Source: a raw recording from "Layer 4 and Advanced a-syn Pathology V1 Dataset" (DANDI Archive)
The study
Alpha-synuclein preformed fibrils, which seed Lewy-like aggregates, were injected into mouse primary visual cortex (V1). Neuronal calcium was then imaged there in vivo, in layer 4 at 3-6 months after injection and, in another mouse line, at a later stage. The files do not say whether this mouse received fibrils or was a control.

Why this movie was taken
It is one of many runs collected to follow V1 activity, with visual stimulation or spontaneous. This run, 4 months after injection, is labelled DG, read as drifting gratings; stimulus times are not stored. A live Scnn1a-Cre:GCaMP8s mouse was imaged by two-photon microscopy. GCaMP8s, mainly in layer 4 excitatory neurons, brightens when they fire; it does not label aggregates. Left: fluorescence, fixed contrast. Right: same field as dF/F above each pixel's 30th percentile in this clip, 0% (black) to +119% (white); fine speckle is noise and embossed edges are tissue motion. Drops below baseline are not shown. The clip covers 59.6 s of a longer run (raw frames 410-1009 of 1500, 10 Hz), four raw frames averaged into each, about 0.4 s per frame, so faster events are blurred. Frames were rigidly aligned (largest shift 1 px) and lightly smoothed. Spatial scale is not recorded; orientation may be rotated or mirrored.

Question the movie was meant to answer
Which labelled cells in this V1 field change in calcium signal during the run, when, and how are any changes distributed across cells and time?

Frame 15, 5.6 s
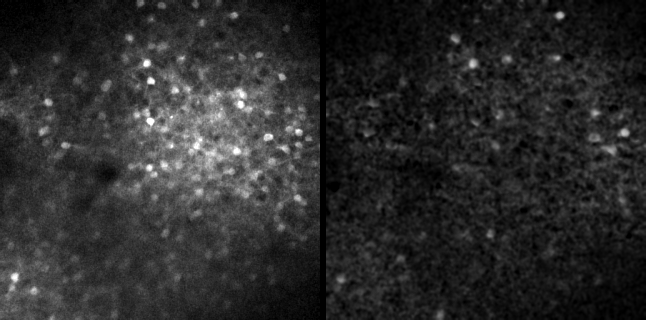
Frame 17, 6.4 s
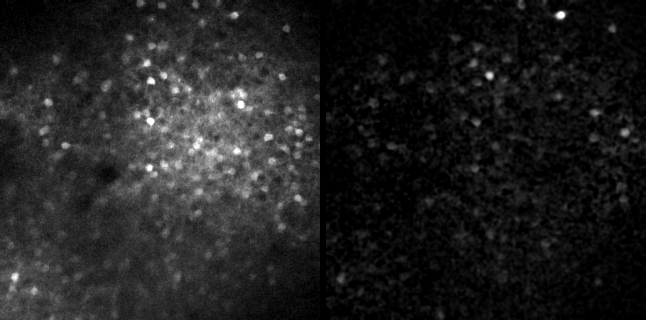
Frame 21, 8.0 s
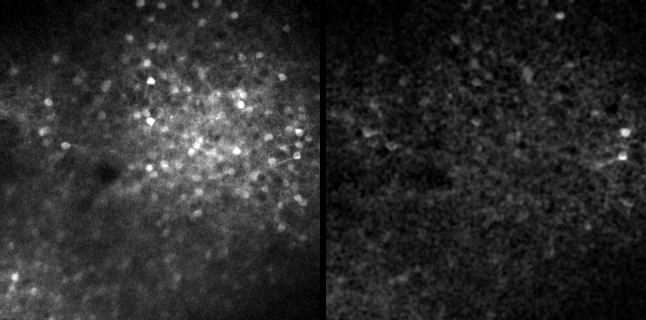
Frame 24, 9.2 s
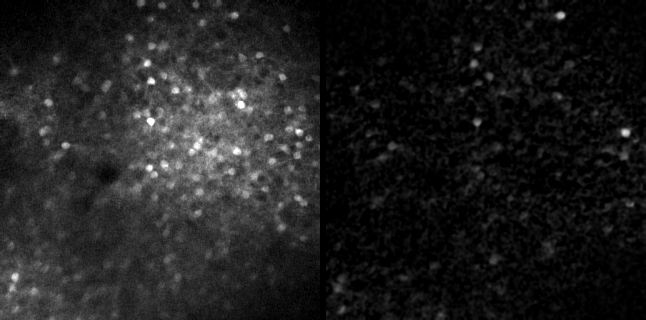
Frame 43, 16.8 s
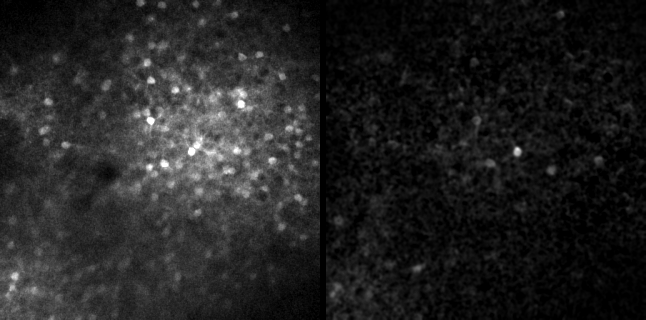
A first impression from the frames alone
Holes in the diffuse rises argue against a pure brightness change. Seen: while neuropil dF/F rises, several soma-sized spots stay dark, and the vessel-like gap stays dark at 5.6 and 8.0-8.4 s. Inference: a multiplicative brightness change would raise every pixel by the same fraction, including somata and the gap, while added stray light would raise dF/F most in the dim gap. Neither predicts this pattern, so part of the rise probably comes from dendrites and axons. This would help settle an ambiguity the notes leave open. Some holes could be moving cell edges, especially at 8.4 s, vessel dilation could darken the gap, and a detector offset would distort dF/F in dim pixels.

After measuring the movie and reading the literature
Quiet bright cells lag the tissue's broad glow
When this field of mouse visual cortex brightens broadly, 105 of 142 quiet labelled cell bodies brighten less than their surroundings (typically by about 15%), so a uniform brightness change alone is unlikely, but the dark vessel-like gap does brighten and looked still mainly because the display suppresses dim pixels.

The test that would settle the cause, an activity-independent channel or known stimulus times, cannot be run here. What follows separates a modest measured result from an inferred mechanism.

The first reader saw broad rises in layer 4 of visual cortex during which cell-sized spots and a vessel-like gap stayed dark, and inferred that the rise is more than a brightness change. The gap evidence fails. In signed data the gap rises at all nine peak frames, by 8-15%. It looks black because the right panel damps dim pixels to about a quarter or a third of their true change, and its remaining deficit vanishes with a dark level 5-10 units higher.

The holes are a mixture. They are commoner at peaks and occur in a still frame, but displaced frames hold the most, only 20-43% lie on bright somata (chance 11%), and most are weaker rises rather than none. Unlabelled cell-sized shadows rise like their surroundings, slope 0.97. In several single frames the somata show no deficit at all.

The sound evidence is an average. Quiet labelled somata, chosen in one half of the movie and measured in still frames of the other, follow local neuropil with slope below 1 in 105 of 142 cells; 37 do not. The median is 0.85 [0.79-0.92]. Random neuropil and a simulated pure gain change both give 0.98. Regressing blur and motion leaves 0.86, and dark levels 30 units lower to 10 higher leave 0.93-0.82. Uniform gain as the sole cause is unlikely, though a lower dark level narrows the margin.

Neuropil alone is not shown either. Extrapolation leaves 0.46 of the change unexplained by dilution, between the simulated extremes, and one component carries 89.5% of regional variance. Co-activity of somata, partial gain, haemodynamic occlusion or focus could supply it.

The deficit is clear in two other grating runs, both from other mice (107 of 138 and 113 of 158 cells), although blur regression weakens the second. It is marginal in another run of this mouse (75 of 124), and not shown in two spontaneous runs (48 of 94 and 54 of 96). These runs fluctuate less, so no contrast between conditions is claimed.

Processing matters: display damping produced the dark gap, and display clipping could flatten the brightest somata, which were excluded. Averaging four frames blurs motion but would not by itself favour somata over neuropil (inference).

Coherent, grating-driven neuropil and its leakage into somata and vessels were measured in V1 (PMC5519560). No paper on this dataset was found. This is an expected, known effect.

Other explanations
1. Uniform laser or detector gain alone. For: 89.5% common variance, tile slopes near 1. Against: soma slope 0.85 [0.79-0.92] vs 0.98 simulated; no dark level tried brings both gap/ring and soma/ring to 1. About 7% alone; about 35% as a contributor.

2. Haemodynamic occlusion, gain-like and possibly uneven. PMC12119086 reports such GFP changes in V1, with population changes near the couple-of-percent scale at running onset and a decrease to gratings; rises here are 11-18%. Does not by itself predict the somatic deficit. About 8% as main cause.

3. Axial focus change. For: fitted blur term correlates with the rise (r 0.51). Against: regressing blur and motion leaves 0.86 in this movie. In mouse 1420 it removes about half the deficit. Linear regression cannot exclude it; about 20% as contributor.

4. Lateral motion. For: most dips occur in displaced frames 22, 107, 117. Against: R2 0.08; still-frame measurement; dips at 0.19 px. Explains part of the visible holes.

5. Added stray light. Would raise dF/F most in dim places; gap and corners do not exceed their reference at dark 183 (0.52-0.86). This depends on dark level, and some corners exceed 1 at 188-193, so it is disfavoured, not excluded. About 5%.

6. Somata decaying from earlier activity appear as dips. Recurrence up to 0.40 between neighbouring late events; untested cell by cell.

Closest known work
Nearest: PMC5519560 (opened passages), mouse V1 layer 2/3 with OGB and GCaMP6s. Same: neuropil is strongly driven by gratings, coherent to at least 200 um, and contaminates somata (typical scale 0.6, measured from vessel lumens). Differs: layer, indicator, known stimulus times, no fibrils. Left as new: only that the mixing is also seen in these layer 4 GCaMP8s recordings, which is expected.

PMC12119086 (opened passages): gain-like haemodynamic occlusion with GFP in V1; differs in using an activity-independent fluorophore.

PMC8643497 (opened on 'neuropil' only): cortical imaging after striatal fibril seeding, routine neuropil correction; different region and purpose.

PMC5823956, FISSA (abstract only, not opened): out-of-focus neuropil contaminates somatic ROIs.

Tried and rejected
Gap dark through vessel dilation: unneeded, since it rises and display damping explains most of its darkness. Unlabelled spots as non-rising: slope 0.97. Two almost flat somata (slopes 0.08, 0.16) as a ceiling on gain: not used, since they are bright enough to risk display clipping; 28 ROIs with clipped pixels were dropped and a stricter limit used in a check. Single-cell ceilings: remaining upper bounds were 0.52 and above, and chance anti-correlated activity could lower them. Claim of repeat in all three other grating runs: narrowed, because one fails at a lower dark level.

